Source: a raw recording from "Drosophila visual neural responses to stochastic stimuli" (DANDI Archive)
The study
The authors altered ion channel expression in single cell types of the fly motion-detection circuit and asked how the timing of excitatory and inhibitory inputs to direction-selective T4 and T5 cells sets their speed tuning. Tm3 is one of the excitatory inputs to T4.

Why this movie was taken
It is one of many recordings made to measure visual responses of individual cell types in control and manipulated flies. This is a living female fly with RNAi against the potassium channel slowpoke in Tm3. Tm3 neurons in the optic lobe express GCaMP6f (brighter when calcium rises), imaged by two-photon at 930 nm. The label includes "Axons", but no structure is marked in the frames. One greyscale panel; scale not recorded; orientation may be rotated or mirrored. The clip is a 59.69 s excerpt of a longer session: 195 frames, each averaging 4 raw frames, about 0.31 s apart (using the stated 13 Hz; the file header conflicts), so faster changes are blurred. Visual stimuli were used, but what was shown and when is not stored. Stripes or uniform flicker are probably stray stimulus light. Frames appear already motion-corrected, which can leave jumps or black margins; bleaching is uncorrected. Contrast is fixed within this clip but differs between movies.

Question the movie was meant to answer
How does calcium in Tm3 neurons with slowpoke RNAi vary over time and across the field during a visual stimulation session?

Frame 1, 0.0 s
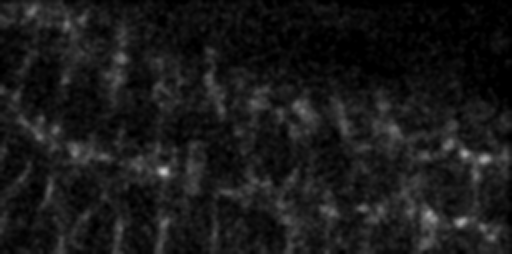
These are Tm3 neurons, a columnar cell type of the fly optic lobe whose collaterals spread over several neighbouring columns. Each cell receives lamina signals, mainly from L1, in the outer medulla. It sends its axon through the deeper medulla, where its cholinergic terminals excite T4 dendrites in layer M10, and on to the lobula. L1 is active in darkness and releases glutamate, and Tm3 responds to brightening; glutamate-gated chloride channels and GABA receptors both contribute to that inversion [PMC6845231]. Slowpoke is a calcium-activated potassium channel that normally helps repolarize the membrane. Knocking it down should alter how Tm3 responses rise and decay, and so the timing of excitation reaching T4. GCaMP6f reports the resulting calcium, though at 0.31 s per frame fine kinetics will be blurred.

The cells show a columnar, layered plan: thin neurites run roughly parallel and meet two irregular bands of arbors, an outer one bordering empty tissue and an inner one, with small swellings that are probably synaptic varicosities. The "Axons" label suggests deep terminals, but Tm3 also carries wide collaterals in M1 and M5 [PMC5435463], so two neighbouring bands could instead be those input arbors; the layers are unmarked. GCaMP signal is moderate, with a few varicosities standing out. One frame cannot tell a resting level from partial activity, nor high calcium from greater expression.

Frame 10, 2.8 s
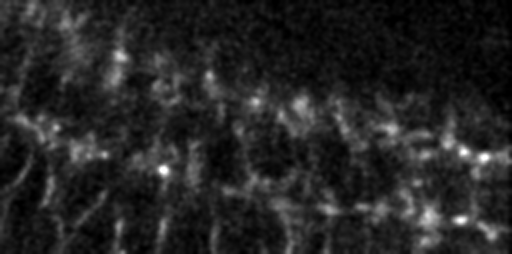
Tm3 cells across many columns raise calcium together twice. GCaMP signal climbs by about half at 0.6-0.9 s, drops sharply by 1.2 s, stays low from 1.5 to 2.5 s, then rises by nearly half within one frame at 2.8 s. Both arbor bands and several connecting neurites take part, and the paired outer-band varicosities brighten and dim in place. The trough only returns to the level of the first frame, so that level may be a lull between responses rather than rest.

Such synchrony fits input shared across columns, probably brightening that relieves L1's inhibition and depolarizes many Tm3 cells, opening voltage-gated calcium channels. Without stimulus records this remains a guess, but the faint signal beyond the arbors swings up and down throughout, as stray light from a changing stimulus would. Those swings are small: at 2.8 s they amount to less than a fifth of the arbors' gain, and fine and coarse structure brighten together, so neither stray light nor focus explains the rise. The falls show that calcium still clears quickly despite the slowpoke RNAi; whether it clears more slowly than normal needs control flies.

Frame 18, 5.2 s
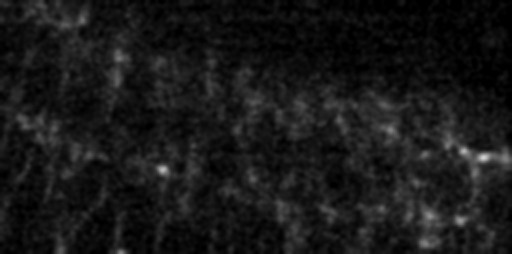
The Tm3 population holds calcium high for about two seconds, wavering strongly, then returns toward a low state. GCaMP signal is high at 3.1-3.4 s, falls by about a quarter at 3.7 and again at 4.3 s, and recovers each time, reaching an equal or slightly higher peak at 4.6 s. It then drops by 4.9 s and further by 5.2 s. Both arbor bands move together, so shared drive probably fluctuates and then ends, letting calcium channels close while pumps and exchangers clear the calcium. The stray light beyond the arbors swings through 4.3 s and settles as calcium begins to fall, which fits a changing visual stimulus coming to its end.

The neurites below the inner band dim most, while a few varicosities, including the pair at one end of the outer band, stay bright. That could reflect slower local clearance, higher resting calcium or more indicator.

This episode outlasts the first brief one. In other work Tm3 responses to light steps are transient [PMC6845231], so repeated or fluctuating stimulation is a likely cause; slowpoke loss could lengthen responses, but the quick dips argue against a fixed slow clearance.

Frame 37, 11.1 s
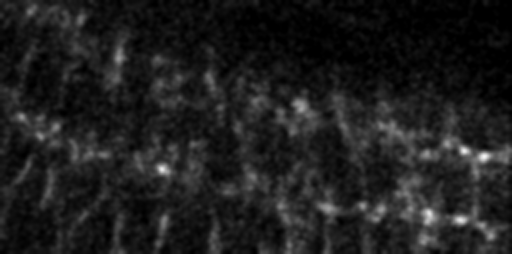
Tm3 cells fall into a quiet period of about three seconds, then recover calcium together. GCaMP signal keeps fading from 5.2 s, reaches its floor by about 6.8 s and stays there through 9.2 s, roughly half the level of the first frame, so that frame showed partial activity rather than rest. Calcium begins to climb at 9.5 s, and by 10.2-10.5 s both arbor bands and the neurites between and below them are bright again, easing only slightly by 11.1 s. Shared drive has probably been withdrawn and then returned. The stray light beyond the arbors holds steady at an intermediate level during the quiet, then again swings above and below it, so the quiet phase may be an unchanging background and the active phase a fluctuating stimulus.

The paired outer-band varicosities also nearly vanish before returning in place, so their brightness at 5.2 s was mostly raised calcium, not just high resting calcium or abundant indicator. Their slow tail could reflect calcium loading during the long episode, waning input, slower local clearance or slowpoke loss; this clip cannot separate these.

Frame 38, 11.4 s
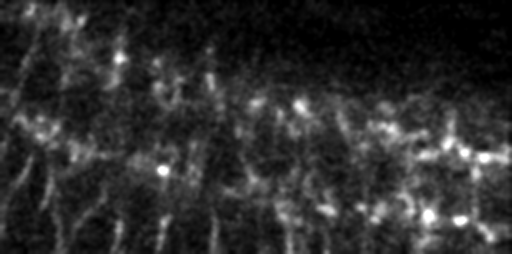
Tm3 cells add a further calcium rise to the already raised level, within one frame at 11.4 s. GCaMP signal grows by about 1.6 times across both arbor bands, so the drive is shared. Varicosities gain 1.5 to 2 times, most of all the swelling beside the outer-band pair, while the neurites below the inner band gain about 1.4 to 1.5 times. The shared drive has probably strengthened or been renewed, depolarizing the cells again before calcium had cleared. A somewhat larger gain in varicosities fits calcium entering mainly through voltage-gated channels concentrated there, which in other neurons mark presynaptic sites, but the difference is modest and the layer is uncertain.

The gain is mostly calcium. Fine and coarse structure brighten by the same factor, which a focus change would not produce, and the region well beyond the arbors does not brighten at all, so stray light adds nothing. A rise this abrupt says nothing specific about slowpoke loss.

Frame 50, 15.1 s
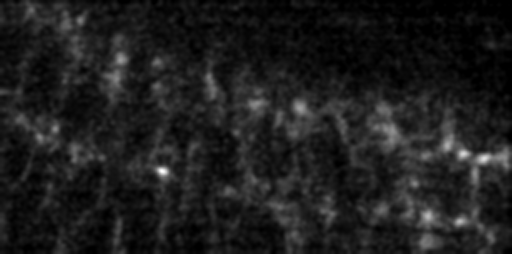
Tm3 cells keep calcium high for about three more seconds, sag early, then climb to their strongest response so far before losing it abruptly. GCaMP signal dips in both arbor bands at 11.7-12.0 s, recovers by 12.6-13.2 s and peaks at 14.2 s, about a fifth above the 11.4 s peak. It is still strong at 14.5 s and falls by 14.8 and 15.1 s. The climb suggests renewed and strengthening shared excitation, probably fluctuating brightening, rather than calcium slowly draining after one stimulus. The final fall fits withdrawal of that drive, with calcium channels closing and extrusion taking over.

The loss is uneven. By 15.1 s the neurites below the inner band are already close to their resting signal, while the outer-band pair and one isolated inner-band varicosity keep about half of their rise. Thin processes have more membrane for their volume, so they may extrude calcium faster; the varicosities may also buffer more calcium or hold more indicator. The arbors stay in register and fine detail fades in step with coarse structure, so defocus is not the main cause. The effect of slowpoke loss stays unresolved.

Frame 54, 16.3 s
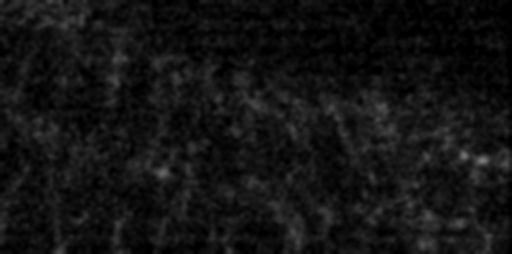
Tm3 cells continue to clear calcium without any renewed drive, and the population settles toward its quiet state. GCaMP signal falls steadily in both arbor bands, losing about three-quarters of its remaining height by 15.7 s and then declining more slowly to 16.3 s. This shape fits pumps and exchangers removing calcium after channels close, with GCaMP6f's own unbinding adding to the tail. The isolated inner-band varicosity and the outer-band pair fade in place, which supports a real calcium fall.

The outer-band pair is again among the last to dim, as it was after the episode ending near 5 s, keeping roughly a tenth of its rise at 16.3 s. The repeat hints at a local property, such as more indicator, stronger buffering or slower extrusion, although calcium loading during the long episode could also contribute. Slowpoke loss could prolong calcium entry, but that needs control flies.

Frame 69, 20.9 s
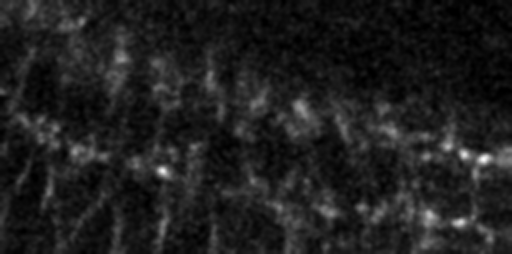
Tm3 cells rest for about three seconds and then raise calcium together across many columns. GCaMP signal drifts to its lowest level from 17.2 through 19.4 s, recovers modestly by 19.7-20.3 s and climbs steeply by 20.6-20.9 s in both arbor bands and the neurites below. Stray light beyond the arbors, steady through the quiet, starts to swing again at 19.4-20.0 s, so a fluctuating stimulus has probably resumed; its first changes seem to excite Tm3 only weakly before stronger drive arrives. The outer-band pair and isolated inner-band varicosity relight in place. The thin neurite linking the two bands beside the pair roughly doubles from its faint resting signal, consistent with calcium rising across layers of one cell.

High states ended near 5 and 15 s and returned near 10 and 20 s, hinting at a roughly ten-second stimulus cycle, probably alternating steady and fluctuating epochs. The near-complete reset between episodes shows that Tm3 cells with reduced slowpoke can still clear calcium within seconds.

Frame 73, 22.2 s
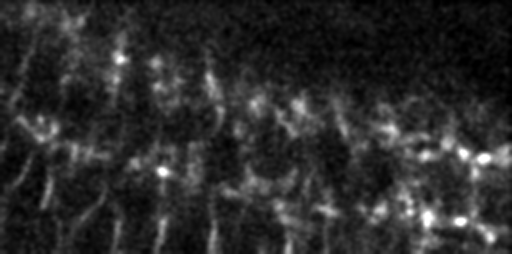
Tm3 cells hold calcium at an intermediate level for about a second, then take a second step up together. GCaMP signal wavers from 20.9 to 21.8 s, peaking slightly at 21.5 s, before climbing by about half within one frame at 22.2 s. The outer-band pair and the neighbouring inner-band varicosities gain most, while other columns and several neurites below the inner band also brighten. The plateau argues against one slow calcium rise or indicator lag, so shared drive has probably been renewed or strengthened, opening more calcium channels.

A rest, a partial recovery and a further jump also occurred between 8 and 11.4 s, which supports a repeating stimulus, though its exact pattern remains a guess. The region well beyond the arbors brightens in the same frame, so stray light adds a little, but only about a seventh of what the bright varicosities gain. Fine and coarse structure grow by similar factors, so focus is not the cause. The recurring strength of the same varicosities fits local differences in calcium entry or indicator content; it does not reveal a slowpoke effect.

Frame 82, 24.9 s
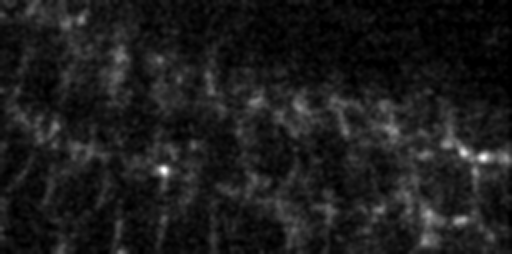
Tm3 cells hold calcium high for just over a second, then lose it in two stages, gradually at first and then steeply. GCaMP signal dips slightly at 22.8 s, recovers to its peak for this episode at 23.4 s, eases in both arbor bands through 24.0 and 24.6 s, and drops further within one frame at 24.9 s. The early sag could reflect adaptation or weakening input, and the final drop withdrawal of the remaining shared drive. Fine and coarse structure fade together, so defocus explains little of it.

Large inner-band varicosities near the outer-band pair dim by about a quarter by 24.0 s, while the pair stays bright until 24.6 s. The isolated inner-band varicosity also persists, and the neurites below the inner band fall earliest and furthest, so the lag belongs to particular structures rather than to one layer, fitting local differences in geometry, indicator, buffering or extrusion.

High states have now ended near 5, 15 and 25 s. This strengthens the case for a roughly ten-second stimulus cycle, but slowpoke's contribution remains unresolved without controls.

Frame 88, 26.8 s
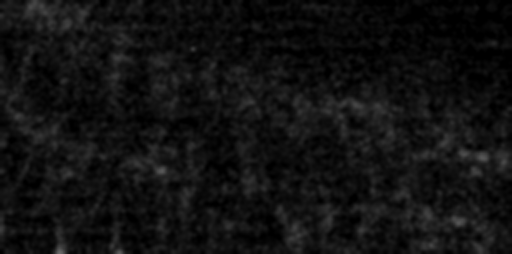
Tm3 cells clear the calcium left from the last episode, with no sign of renewed drive. GCaMP signal falls fastest from 24.9 to about 25.5 s, then declines more slowly, leaving both arbor bands near background by 26.8 s. This slowing decay fits closed calcium channels, with pumps and exchangers removing what remains and the indicator's unbinding adding to the tail.

The outer-band pair and isolated inner-band varicosity fade in place but remain detectable to the end, while the thin neurite beside the pair is barely visible after 25.8 s. Thin processes have more membrane per volume, so they may extrude calcium faster, though their weaker starting signal would also reach noise sooner.

The long episodes ending near 5, 15 and 25 s each leave a tail of roughly two seconds, suggesting a reproducible clearance process or gradually waning input. Whether slowpoke loss lengthens it still needs controls. Two bright spots on neurites at the field's edge at 26.8 s probably reflect tissue movement, not new activity.

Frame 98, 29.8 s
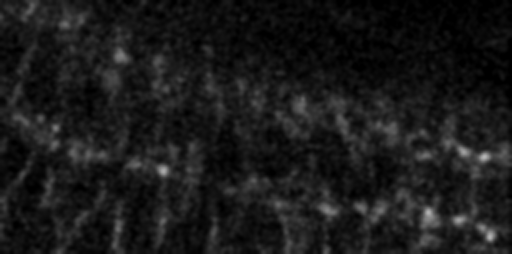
Tm3 cells stay near rest for about another two and a half seconds, then raise calcium together in a third recovery from rest. GCaMP signal stays near background from 26.8 through 29.2 s, with even the outer-band pair almost lost at the end. By 29.8 s both arbor bands, the pair, the isolated inner-band varicosity and many neurites below are bright, at nearly twice the resting signal. Renewed shared excitation has probably depolarized many columns. The region beyond the arbors hardly changes, arguing against stray light, and fine and coarse structure return together, arguing against a focus shift.

Returns near 10, 20 and 30 s strengthen the ten-second cycle. About five seconds separate each major fall from the next rise, longer than the two-second clearance tail, so the quiet phase probably reflects absent drive rather than slow calcium removal.

The thin neurite beside the pair is faintly traceable at 28.9 s while the population is quiet, so it keeps some resting indicator signal, and its visibility alone is weak evidence for calcium filling or faster extrusion.

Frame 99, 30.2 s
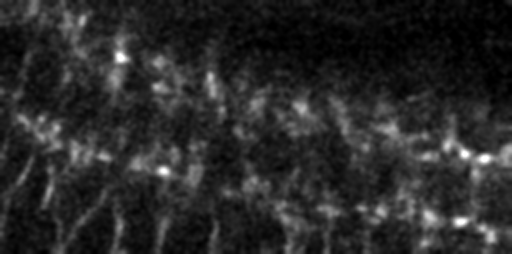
Tm3 cells are still raising calcium as the fourth high state builds, one frame after it became visible. GCaMP signal grows by roughly 1.8 times across both arbor bands. In the outer band the pair, the adjacent swelling and several other columns gain about 1.7 to 2.3 times. In the inner band the isolated varicosity gains about 1.7 times and the varicosities near the pair 1.3 to 1.8 times, and the neurites below also brighten. Such a broad gain fits continued shared excitation bringing in calcium across many columns, although a response that began partway through the previous averaged frame would look the same.

The region well beyond the arbors barely changes, which argues against stray light, and fine and coarse structure grow by the same factor, so sharper focus is not needed to explain the gain. This rise follows onset without the roughly one-second plateau seen before the jumps at 11.4 and 22.2 s, so drive was probably strong from the start. It does not isolate a slowpoke effect.

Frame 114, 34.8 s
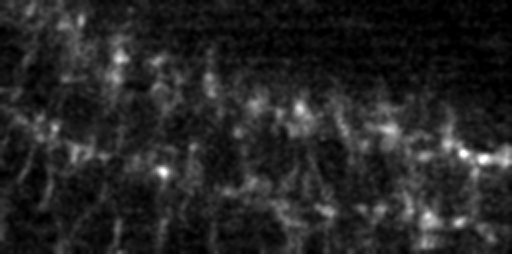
Tm3 cells let calcium fall after the onset response, then raise it again together within the same high state, to a higher peak. GCaMP signal dims in both arbor bands by about a quarter through 31.7 s, jumps at 32.0 s and peaks at 32.3 s, eases by 33.5 s, recovers slightly at 34.2 s and remains raised at 34.8 s. The first response probably adapts, or its drive wanes, before renewed excitation reopens calcium channels.

Rebounds also occurred within the earlier episodes, but their timing and shape differ: calcium climbed gradually to 14.2 s in one and stepped up at 22.2 s in another. A fluctuating stimulus that varies from cycle to cycle fits this better than a fixed pair of excitatory phases.

The outer-band pair stays bright throughout. Both neighbouring inner-band varicosities regain or exceed their 30.2 s level at the rebound, one by about half and the other by about a tenth; the second then declines further by 34.8 s. Different local input or adaptation could explain this. The dip within 1.5 s shows calcium still falling despite reduced slowpoke, but its kinetics need controls.

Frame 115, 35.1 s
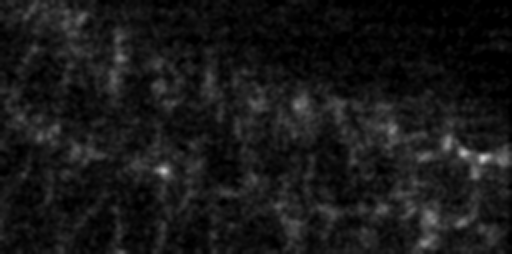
Tm3 cells lose much of their raised calcium together within one frame, ending the fourth long high state. GCaMP signal falls in both arbor bands and most neurites below, so shared excitation has probably been withdrawn across columns, letting calcium channels close while extrusion continues. Falls near 5, 15, 25 and now 35 s fit the ten-second cycle.

The outer-band pair and isolated inner-band varicosity dim but still stand out. In this frame the pair keeps about half of its rise, the varicosities near it about two-fifths and the neurites below about a third or less. The pair therefore begins to fall with its neighbours, and its persistence reflects a higher starting level together with slightly slower local clearance.

Fine and coarse structure fade by the same factor and the arbors stay in register, so defocus is not the main cause. An abrupt fall shows that Tm3 calcium can begin dropping promptly despite slowpoke RNAi, but 0.31 s sampling prevents a reliable decay rate.

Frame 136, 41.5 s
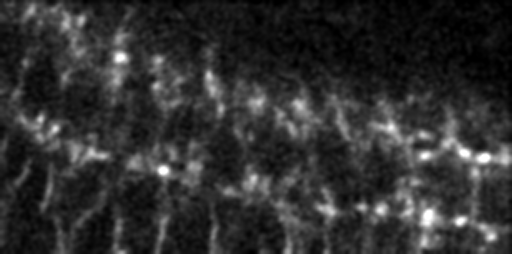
Tm3 cells rest through a fourth quiet phase, then raise calcium together and drive it higher still. GCaMP signal is near background in most arbors by 36.3 s and stays low through 39.4 s. It lifts weakly at 39.7-40.3 s, then both arbor bands and the neurites below recover by 40.6 s and are much brighter at 41.5 s. Shared drive has probably been withdrawn and then restored. A return near 40 s fits the ten-second cycle.

The later gain looks mostly like real calcium: the neurites below are already sharp at 40.6 s and keep their shape, while varicosities across many columns brighten in place and the region well beyond the arbors changes little. This second step resembles the 11.4 and 22.2 s rises, whereas the episode beginning at 29.8 s jumped within two frames, so drive within each episode probably varies. The fifth high state peaks about as high as the two before it, and the resting signal is unchanged, arguing against severe fatigue or bleaching so far.

The outer-band pair and isolated inner-band varicosity again fade last, supporting a stable local property, though not specifically a slowpoke effect.

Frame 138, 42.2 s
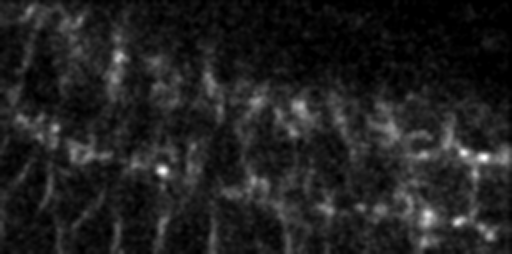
Tm3 cells let calcium fall promptly from the peak at 41.5 s but do not return to rest. GCaMP signal drops by about a quarter across both arbor bands by 41.8 s, then more modestly by 42.2 s. Excitation has probably waned or the response has adapted, so fewer calcium channels stay open while extrusion continues. Similar early sags followed the peaks at 11.4 and 30.2 s. With the ten-second cycle, this looks more like a decline within an episode than its end.

The loss is broadly even. The outer-band pair, the swelling beside it, the large inner-band varicosities, the isolated varicosity and the neurites below each lose roughly a quarter to a third of their signal, which fits a shared reduction of drive rather than local failures. Several neurites below, and the one linking the bands beside the pair, remain distinct at 42.2 s, and fine and coarse structure fade together, so defocus is unlikely. Tm3 calcium can therefore still turn downward within a frame despite slowpoke RNAi, perhaps helped by other potassium channels or falling input.

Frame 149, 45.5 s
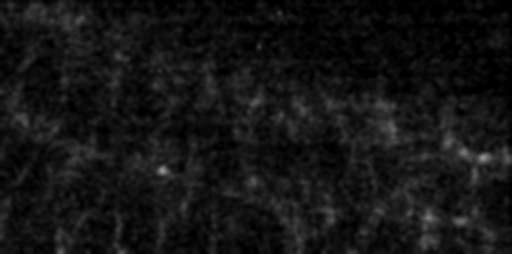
Tm3 cells raise calcium together three more times within the fifth high state, then lose most of it as the episode ends. GCaMP signal in both arbor bands jumps at 42.5 s, dips, peaks again at 43.4 s, falls by about two-fifths by 44.0 s, and rebounds fully at 44.6 s. It then drops at 44.9 s and falls steeply by 45.5 s. Peaks roughly a second apart, shared by many columns, suggest that excitation itself came and went, reopening calcium channels each time, until it was finally withdrawn. The final fall near 45 s again fits a ten-second cycle, but the run of peaks differs from earlier episodes, so the drive inside each cycle probably varies.

The outer-band pair, the neurite linking the bands and the inner-band varicosities beside it rise and dip together, consistent with calcium changing across layers. By 45.5 s the pair, the inner-band varicosities and the neurites keep similar shares of their 44.9 s rise, so the pair's prominence here owes most to its higher starting level. Fine and coarse structure fade alike, so defocus matters little, but the sampling is too coarse for a slowpoke-dependent decay rate.

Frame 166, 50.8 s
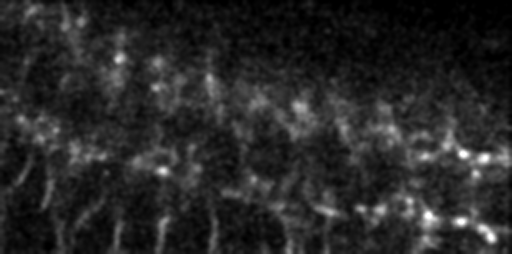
Tm3 cells finish clearing calcium, rest for a fifth time, then respond strongly together again as the sixth high state begins. GCaMP signal is close to rest in both arbor bands by 46.2-46.5 s and stays near background to 49.2 s. It recovers modestly by 49.8 s, steps up at 50.2 s, holds at 50.5 s and is far brighter by 50.8 s. Shared drive has probably been withdrawn and then restored, and a return near 50 s again fits the ten-second cycle.

The isolated inner-band varicosity is faintly visible at 45.5 s but already near rest at 46.5 s, so its clearance is not markedly prolonged.

Neurites below the inner band are already distinct at 49.8 s and roughly double by 50.8 s, whereas varicosities in both bands double or nearly triple, as between 40.6 and 41.5 s. This fits somewhat greater calcium entry or indicator content in the swellings, which may be synaptic sites, although neurites clearly take part. So strong a response this late argues against severe fatigue or bleaching, and shows that calcium still resets between episodes despite slowpoke RNAi.

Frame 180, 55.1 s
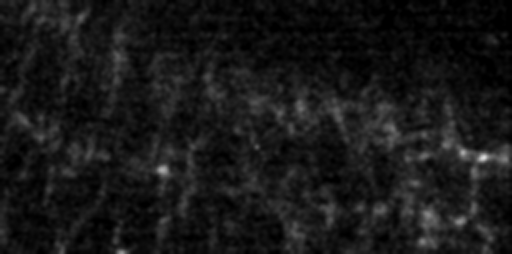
Tm3 cells carry the sixth high state for about four more seconds, raising calcium to its highest within this episode before losing much of it together by 55.1 s. GCaMP signal wavers after 50.8 s, sags to a trough in both arbor bands at 52.0 s, then climbs to a strong peak at 53.2 s. It dips at 53.5 s, peaks again at 54.2 s and falls from 54.5 s onward. The sag probably reflects adaptation or waning drive, and the two later peaks, both above the opening response, renewed shared excitation. A final drop near 55 s fits withdrawal of that excitation, the sixth such fall on the roughly ten-second cycle.

Between 54.2 and 54.5 s the isolated inner-band varicosity loses little while a large varicosity near the outer-band pair loses about a quarter, so calcium clears at different rates in different swellings. The neurite linking the bands remains traceable at 55.1 s while neurites below the inner band have dimmed most. Fine structure is kept as the signal falls, which argues against defocus, but the sampling cannot give a slowpoke-dependent decay rate.

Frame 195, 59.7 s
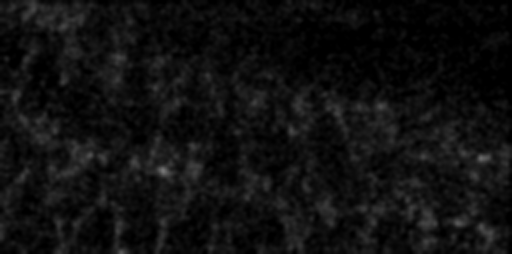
Tm3 cells clear the calcium of the sixth high state, rest for about three and a half seconds, and may be starting another response as the clip ends. GCaMP signal falls fastest in both arbor bands by 55.7 s, reaches its floor by about 56.0 s and stays near background through 59.4 s. As before, this fits withdrawn drive followed by calcium extrusion and indicator unbinding. The linking neurite remains faintly traceable at 58.2 and 59.1 s, so that cell is still partly in focus during the quiet phase, which supports a real calcium loss.

At 59.7 s the isolated inner-band varicosity rises clearly above its resting scatter, and one member of the outer-band pair and several neurites below gain slightly. The stray light beyond the arbors dips rather than rises, so it cannot supply this gain. A weak onset here fits the ten-second cycle and resembles the modest starts at 20.3 and 49.8 s, but it is one frame and small.

Tm3 calcium thus resets after all six long episodes despite slowpoke RNAi; whether its timing is altered needs control flies and stimulus records.

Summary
Tm3 neurons carry brightening signals from the lamina through the medulla, where they excite T4. Across many columns, Tm3 calcium, reported by GCaMP6f, alternated between raised and resting states in a roughly ten-second cycle. The clip opens partly active, with a brief rise at 0.6-0.9 s and a longer, wavering one at 2.8-4.6 s. Further high states began near 10, 20, 30, 40 and 50 s. Six ended, near 5, 15, 25, 35, 45 and 55 s. A faint gain at 59.7 s may start another response.

Both arbor bands and many neurites took part, so a shared visual drive probably depolarized the cells and opened calcium channels. Stray light beyond the arbors held steady in quiet phases and swung above and below that level in active ones, so the drive was probably a fluctuating stimulus. Calcium repeatedly sagged and rebounded within an episode, and the strongest response came at 14.2 s. When the drive ended, closing channels and extrusion probably brought calcium down, mostly within one to two seconds. Resting signal and later peaks barely changed, arguing against severe fatigue or bleaching. Fine and coarse structure rose and fell together, so focus explains little.

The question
The movie answers this partly. Over time, Tm3 calcium with slowpoke RNAi rises and falls repeatedly, on a cycle of about ten seconds if the 13 Hz rate is right. A control recording with no manipulation and a second slowpoke-RNAi fly show the same cycle, so it belongs to the stimulus schedule rather than to slowpoke loss. Across the field, columns change together but unequally: the outer-band pair and isolated inner-band varicosity stay prominent, while neurites below the inner band fall first. Compare the peak at 14.2 s, the partly fallen state at 15.1 s and the quiet state at 26.8 s. At this frame rate the falls look about as quick as in that control, but it is one fly, probably seen in different layers, so a timing effect is not excluded. Stimulus times are missing and the layers are unmarked; the two bands may be M1 and M5 input arbors rather than deep terminals.

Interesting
1. Tm3 calcium fluctuates within every episode, but not in one fixed pattern: it climbs to 14.2 s in one, peaks at 32.3 s in another, and peaks four times between 41.5 and 44.6 s in a third. A stimulus that varies between cycles is likely; adaptation and recovery may contribute. Confidence in the variation is high, in its cause moderate. Aligning responses to stimulus records and repeating identical stimuli would test this.

2. Structures clear calcium at different rates. On average, in the third frame of a decline the outer-band pair keeps about half of its rise, inner-band varicosities near it about a third, and neurites below the inner band a fifth or so, each relative to its own height. Surface-to-volume ratio, buffering or indicator nearing saturation in bright swellings could explain this. Confidence in the ordering is fairly high, in mechanism low. A calcium-insensitive second fluorophore and faster imaging, with controls, would help.

3. Between 40.6 and 41.5 s, varicosities gain about 40-85% and neurites that are already sharp about 25-40%, suggesting more calcium entry in the swellings. Whether these are release sites or input sites is unknown, and indicator content may contribute, so confidence is low to moderate. Volumetric imaging with layer and active-zone labels, then Cacophony knockdown in Tm3, could test it.

